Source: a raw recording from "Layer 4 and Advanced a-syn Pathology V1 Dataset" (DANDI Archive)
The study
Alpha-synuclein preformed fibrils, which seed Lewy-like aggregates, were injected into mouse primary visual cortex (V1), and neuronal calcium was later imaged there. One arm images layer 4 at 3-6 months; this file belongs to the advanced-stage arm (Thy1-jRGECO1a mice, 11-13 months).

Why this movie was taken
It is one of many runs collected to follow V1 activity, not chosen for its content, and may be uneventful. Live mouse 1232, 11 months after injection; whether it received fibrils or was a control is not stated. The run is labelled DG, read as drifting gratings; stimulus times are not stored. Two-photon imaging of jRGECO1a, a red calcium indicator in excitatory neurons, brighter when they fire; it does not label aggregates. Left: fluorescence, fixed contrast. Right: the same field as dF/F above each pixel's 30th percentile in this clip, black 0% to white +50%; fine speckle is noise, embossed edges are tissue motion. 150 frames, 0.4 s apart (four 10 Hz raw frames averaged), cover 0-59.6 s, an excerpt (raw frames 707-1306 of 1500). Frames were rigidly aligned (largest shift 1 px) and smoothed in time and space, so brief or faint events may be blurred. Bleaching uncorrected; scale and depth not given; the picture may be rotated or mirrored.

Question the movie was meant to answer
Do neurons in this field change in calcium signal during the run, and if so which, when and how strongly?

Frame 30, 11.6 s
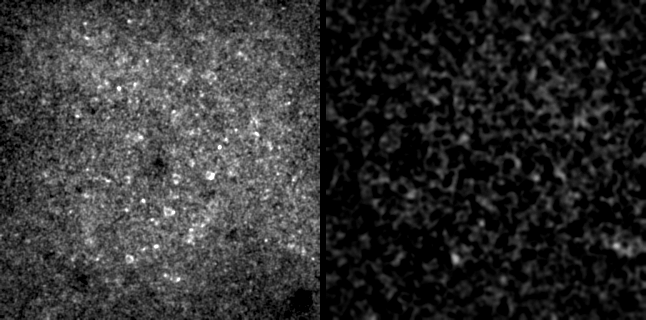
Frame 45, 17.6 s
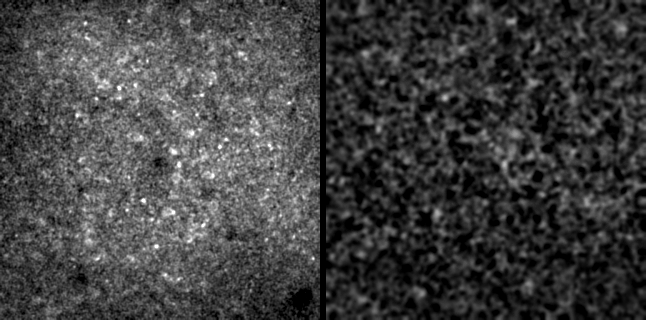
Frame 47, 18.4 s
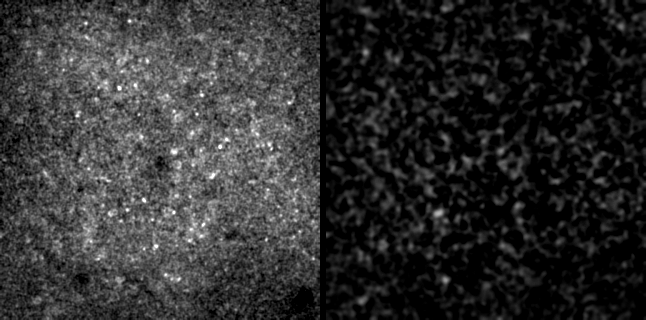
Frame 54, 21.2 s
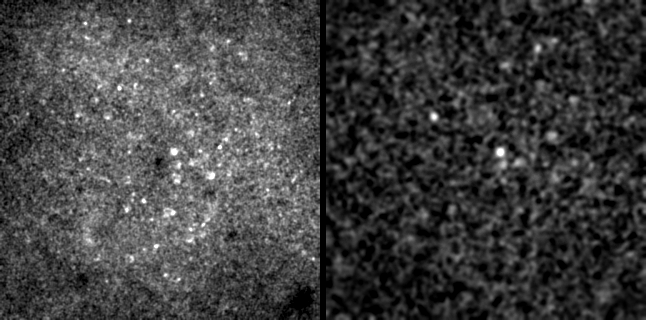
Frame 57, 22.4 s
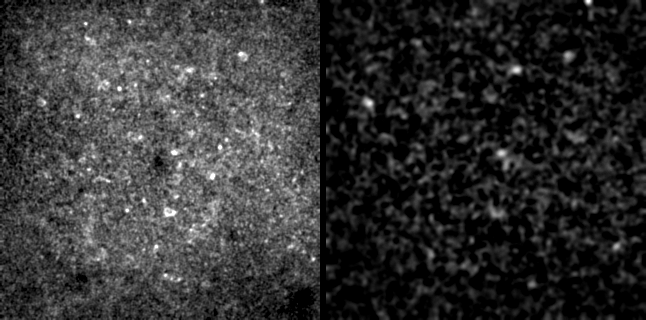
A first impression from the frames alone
Two whole sets of active neurons appear to repeat about 32 s later, suggesting a fixed eight-step stimulus cycle. The notes recorded a 4 s rhythm and four joint episodes of the ring neuron and far-left soma (near 10, 22, 42 and 54 s), but not that these form two pairs about 32 s apart. The match extends to other cells. At 10.0 and 42.4 s the ring neuron, far-left soma and at least two or three upper-left somata occupy matching positions. The soma upper left of the gap follows at 10.8 and 42.8 s, and the lower-right-edge cell at 11.2 and 42.8 s. At 22.0-22.4 and 53.6-54.4 s the upper gap cell, ring neuron, far-left soma and cell above centre recur. Inference: 32 s is eight 4 s steps, so a set of perhaps eight gratings may be replayed in one order, with these cells tuned to two of them. If so, tuning and trial reliability could be recovered without stored stimulus times. Caution: matches were picked by eye, each clip holds under two cycles, some cells also fire at other 4 s multiples, and strong events such as the lower gap cell at 8.8-10.0 s and the upper pair at 52.4-53.2 s lack a clear partner.

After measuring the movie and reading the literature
Visual cortex activity repeats after 32 seconds
In one minute of one mouse visual cortex recording, the pattern of active nerve cells at each 4-second step tends to return 32 seconds later, as expected if a fixed list of eight visual stimuli were replayed, although the stimulus times were not stored and less than two full rounds are visible.

The decisive test could not be run. The clip holds under two 32 s rounds, no stimulus record exists, and cells could not be matched between runs. What follows is recurrence seen once, with its cause inferred.

A V1 neuron tuned to one orientation should fire when that orientation returns, so a fixed list of gratings should bring back the whole pattern of active cells after one list. The first reader saw two such returns, 32 s apart.

Most named cells recur. The far-left soma rises 36-39% at 10.4, 22.4, 42.0 and 54.4 s; the ring neuron, two gap cells and the cell above centre recur less evenly; two of three upper-left somata do not. Without choosing cells, 31 of 53 large events had a partner 32 s later, against 14 of 62 at 28 s and 9 of 45 at 36 s. Cut into fifteen 4 s steps, all seven step pairs 32 s apart are more alike than chance, and the earlier partner is first or second of eight in each. Shuffled step order gives p<0.0002. Picking spots from half the clip, leaving out the named cells or episodes, and correcting for motion do not abolish it. Averaging and smoothing act over neighbouring frames and cannot make an 80-frame lag; no frames are duplicated.

Much limits this. Only 15 of 70 cells are significant alone, and 44 s is the best lag for slightly more cells than 32 s (12 against 11). Events also recur at 12 s (48 of 96) and 20 s (33 of 72). A harsher detrend weakens the effect, removing two components nearly removes it, and places without cells lean the same way.

The two pairs are not separate sets: the 10 and 22 s steps are more alike than either 32 s pair. Similarity at 12, 20 and 44 s is what one eight-step cycle would give if opposite directions sat three or five steps apart. That is inference; an irregular order or a returning arousal state remains possible.

Of four other grating runs, one from the same mouse shows the effect, confounded by slow states; one is weak; two do not. The spontaneous run, from another mouse, has 0 of 70 cells. Runs did not align to a shared schedule.

The nearest paper opened, PMC6181368, already shows tuned V1 cells under eight grating directions in this indicator line. What is left as new is only a probable stimulus cycle for this one run. The full 1500 frames would settle it: a 64 s return, and activity near raw frames 487, 607 and 1447.

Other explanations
1. Stimuli in irregular order that happen to recur at 5 and 8 steps: about 15%. For: a 5-step cycle also scores above chance (p 0.0005); events recur at 12 s (48 of 96) and 20 s (33 of 72) nearly as often as at 32 s. Against: a 5-step cycle predicts similarity at lag 10 (-0.071, p 0.5), and 7 of 7 lag-8 pairs are raised.
2. Arousal or whole-field state returning at about 32 s: about 9%. For: field-mean autocorrelation 0.52 at 32 s (p 0.024); slow states dominate rec_16238669; neuropil places lean the same way. Against: survives removal of frame mean, field-mean regression and the first component.
3. Chance and picking by eye: about 4%. Against: step shuffles, independent cell shifts, ROI choice from half the clip.
4. Artefact of motion, light leak, splicing or display: about 1%. Against: shift SD 0.15 px, regression, no duplicate frames. The vessel light-leak check is weak because that area is clipped to black.
5. Fibril-related rhythm: about 1%; treatment unknown.

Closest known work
PMC6181368 (opened, passages), nearest: same indicator lines, V1, two-photon, gratings in 8 directions, subsets of cells tuned. Differs: stimulus times known, anesthetized, no fibrils. Left as new: only the inferred unstored step cycle in this run.
PMC6448874 (opened, passages): 8 directions, 10 Hz, repeated sets, tuned V1 cells; but 3 s grating plus 5 s gray, order randomised per experiment.
PMC8643497 (opened, passages): cortical imaging in a fibril model; grating, visual and stimul matched only its reference list.
PMC6136155 (not opened, abstract only): uses correlation between two known stimulus repeats.

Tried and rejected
- Full-run test (64 s return, raw frames 487, 607, 1447): cannot be run on the excerpt.
- Matching cells across runs of mouse 1232: no registration (best 0.072 and 0.064), not testable.
- Aligning the field mean of all runs on raw time modulo 32 s: zero shift not special (ranks 5-66 of 80), so no sign of a shared or frame-0-locked order.
- 10/42 s and 22/54 s as two distinct sets: rejected.
- Left-panel peak/MAD ROI picking missed broad cells and took noise; replaced by right-panel variability.
- Three-step detrending raises lag 3 in most movies, so lag 3 from it is not evidence.
- Processing as cause: 1-2-1 smoothing reaches neighbouring frames only, 4-frame averaging acts within 0.4 s, and the 30th-percentile baseline is constant in time, so none can create an 80-frame lag; left-panel traces were used. Removing each cell's mean over 15 steps biases all lags to about -1/14, which the shuffles include.

